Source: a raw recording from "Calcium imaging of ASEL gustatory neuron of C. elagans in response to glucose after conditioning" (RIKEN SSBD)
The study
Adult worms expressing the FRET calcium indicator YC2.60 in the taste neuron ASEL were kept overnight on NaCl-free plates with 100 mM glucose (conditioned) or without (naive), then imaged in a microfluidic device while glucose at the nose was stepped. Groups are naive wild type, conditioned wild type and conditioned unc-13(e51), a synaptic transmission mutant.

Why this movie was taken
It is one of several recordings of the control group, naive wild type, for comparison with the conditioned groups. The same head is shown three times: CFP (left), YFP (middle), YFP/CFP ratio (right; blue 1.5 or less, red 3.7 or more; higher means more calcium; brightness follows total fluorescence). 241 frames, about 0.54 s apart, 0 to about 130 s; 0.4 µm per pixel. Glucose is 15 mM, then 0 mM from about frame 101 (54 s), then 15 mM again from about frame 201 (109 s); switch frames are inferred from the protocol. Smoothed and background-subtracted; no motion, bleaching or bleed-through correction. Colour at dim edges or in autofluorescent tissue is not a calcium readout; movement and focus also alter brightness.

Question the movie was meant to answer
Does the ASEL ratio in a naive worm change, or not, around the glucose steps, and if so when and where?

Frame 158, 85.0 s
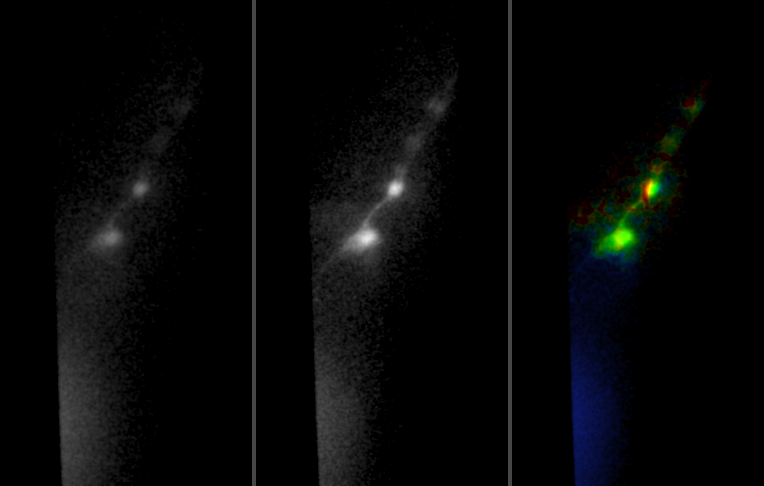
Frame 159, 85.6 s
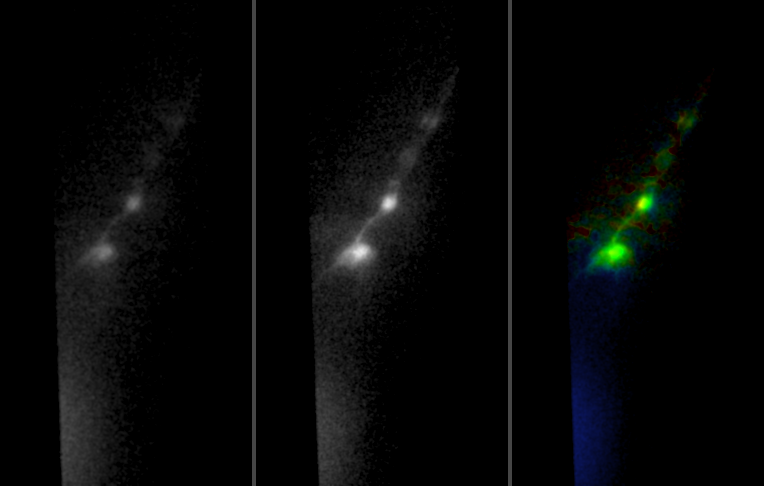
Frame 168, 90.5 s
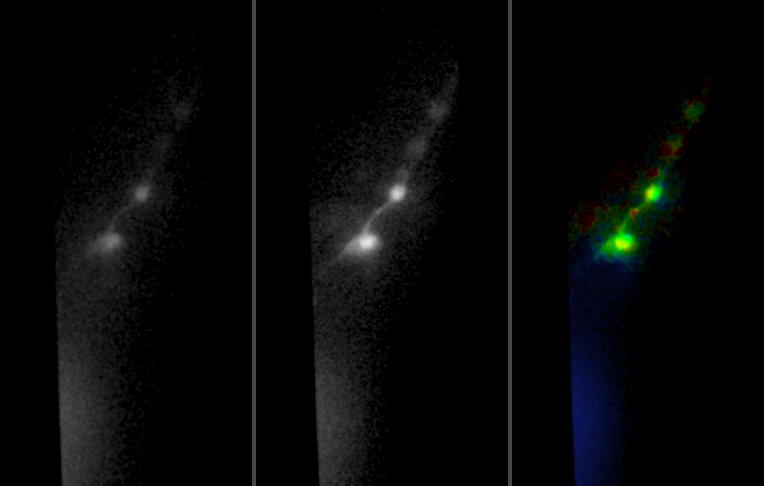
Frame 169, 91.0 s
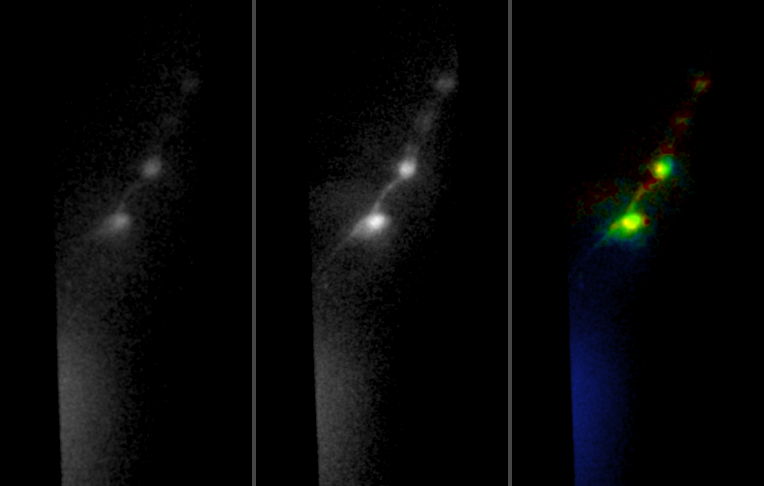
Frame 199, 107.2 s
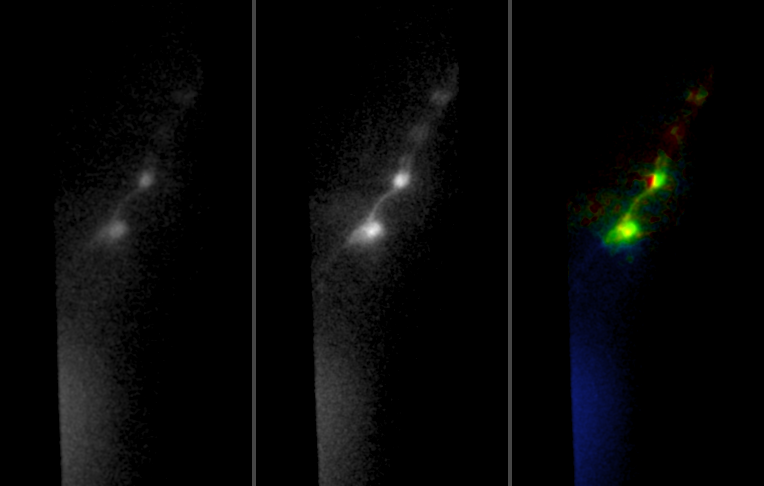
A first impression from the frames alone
A second large calcium rise occurs with no programmed step. The soma climbs from about 2.6 at 88.8 s to about 3.6 at 94.2 s, nearly the first peak, while the protocol holds glucose absent. It takes about 5 s, against about 2 s for the response to removal, and CFP dims as the ratio rises. The different kinetics suggest another trigger: intrinsic excitability once inhibition is lifted, network input, or an uncontrolled flow change. A head advance at 91 s falls within it, but most of the climb follows with the head nearly still.

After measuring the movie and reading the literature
Taste neuron flares again without a programmed stimulus
In one untrained worm the ASEL taste neuron shows a second real calcium rise about 35 s after glucose was removed, with no programmed change; in 4 of 6 worms similar unprompted rises also occur while glucose is present, so glucose removal is not needed for them, but their cause is untested.

What caused the event cannot be tested here: there was no flow tracer, constant-buffer recording or unc-13 movie. What is seen is the calcium change and its recurrence.

After glucose is removed, ASEL calcium in this naive worm jumps, decays for about 25 s, then rises again while the protocol holds glucose at zero. The soma ratio goes from 2.61 at 89.1 s to 3.60 at 94.5 s, close to the first peak of 3.79, and the bright spot on the process follows. CFP falls 13% while YFP rises 20%, as calcium binding predicts. Intestinal autofluorescence is flat, and ROI size or a 2 px channel shift does not remove the rise. Sharpness and area change by about 10%, so a small focus component is present.

The slower climb does not show a different trigger. It takes 4.2 s against 1.9 s for this worm's removal response, but removal responses in the five other worms take 1.0 to 4.0 s.

Nor is glucose absence required. At 20% of each worm's step response I count five unprompted rises in 318 s of initial 15 mM glucose, in 4 of 6 worms, and five in 288 s of 0 mM, also in 4 of 6. Stricter thresholds leave similar small numbers. In naive10 the 15 mM rise is as large as its removal response. Against this, 15 mM always comes first, so settling or light onset may add events, and none occurs in 95 s after glucose returns. Naive2 has no event. Six worms cannot give good rates.

The clear part of the climb begins as the head jumps 8.4 µm forward, and the little rise before it only returns to the 86 s level. Across six worms, however, 3 of 28 advances were followed by a rise, against 2.85 expected by chance. That argues against a general effect of movement, but cannot clear this one event, and flow could change without movement.

My best explanation, about 55%, is an unprompted transient of internal origin, independent of glucose; a local change at the nose takes about 33%. 

The source paper (PMC10503759) plots averages and says calcium stays high while glucose is low; the passages I read describe no individual second rise, and its figures were not viewable. The nearest known results are regenerative depolarisation of ASEL to salt (PMC6401061) and spontaneous activity in ASK (PMC6894930). Left as new is only that unprompted ASEL rises are visible in both glucose states here. A practical point: the 0-50 versus 50-100 s averages include such events on both sides of the step.

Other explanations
1. Real local change at the nose (head position in the stream, flow fluctuation, residual glucose). About 33%; not excluded. For: the climb starts with an 8.4 µm advance; conditioned5 (0 mM) and naive10 (15 mM) rises also begin near advances; naive3 already rises 1.88 to 2.09 with an advance just before the inferred switch; events of naive12 (85-89 s) and naive3 (84-94 s) are close in protocol time. Against: of 28 advances of at least 4 µm outside step windows only 3 are followed by a rise above 20% of the step, against 2.85 expected at random times (permutation p = 0.57; mean change p = 0.18); retreats 1 of 15. In naive3 a 12.4 µm advance at 71 s and an 8.4 µm advance at 121 s gave nothing. This test shows no general coupling; it is weak against a single event and says nothing about flow without movement.
2. Excitability unmasked only by glucose removal, as first proposed. About 8%. For: rides on the raised plateau; main worm has no 15 mM event; none after glucose return in 95 s. Against: equal counts in initial 15 mM.
3. Motion, focus, misalignment or display artefact as the main cause. About 4%. Against: opposite CFP/YFP, similar rise at three ROI sizes and with 2 px misalignment, flat intestine.
4. Synaptic network drive: a form of the best explanation, untested.

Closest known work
Nearest: PMC6401061 (opened in passages): same cell, regenerative all-or-none EGL-19-dependent depolarisation evoked by NaCl; a possible mechanism, but evoked and electrical. 
PMC10503759 (source; opened in passages): same dataset; removal response and averaged persistence, no unprompted transient in passages read. 
PMC6894930 (opened in passages): spontaneous ongoing activity in ASK; same kind of event, different sensory neuron. 
PMC6054637 (opened in passages): AWA pulses stochastically in smooth rising gradients, but gives a single pulse to a step; different cell, needs a gradient. 
PMC8429449 and PMC6333676 (opened in passages): ASEL imaging with NaCl; no spontaneous ASEL event in passages matched. 
Left as new: only that unprompted ASEL calcium rises are visible in these recordings in both glucose states, not found described in the open papers searched.

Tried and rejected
Artefact as the main cause: the movie is background-subtracted, smoothed (sigma 2.5 px for ratio), 8-bit and gamma-coded, without motion, bleaching or bleed-through correction. These can bias absolute ratios and blur neighbours, but cannot easily make CFP fall while YFP rises over 5 s; the values are display-derived. Recording is 2-D, so defocus could contribute a little. Kinetics as evidence for another trigger: rejected (step responses 1.0-4.0 s). Head advances as a general cause: 3 of 28, expected 2.85, not above chance. A fixed-time apparatus event: not supported, since event times differ and naive2 and naive10 lack one at 85-94 s, though naive3 and naive12 are close. A sixth movie could not be opened.

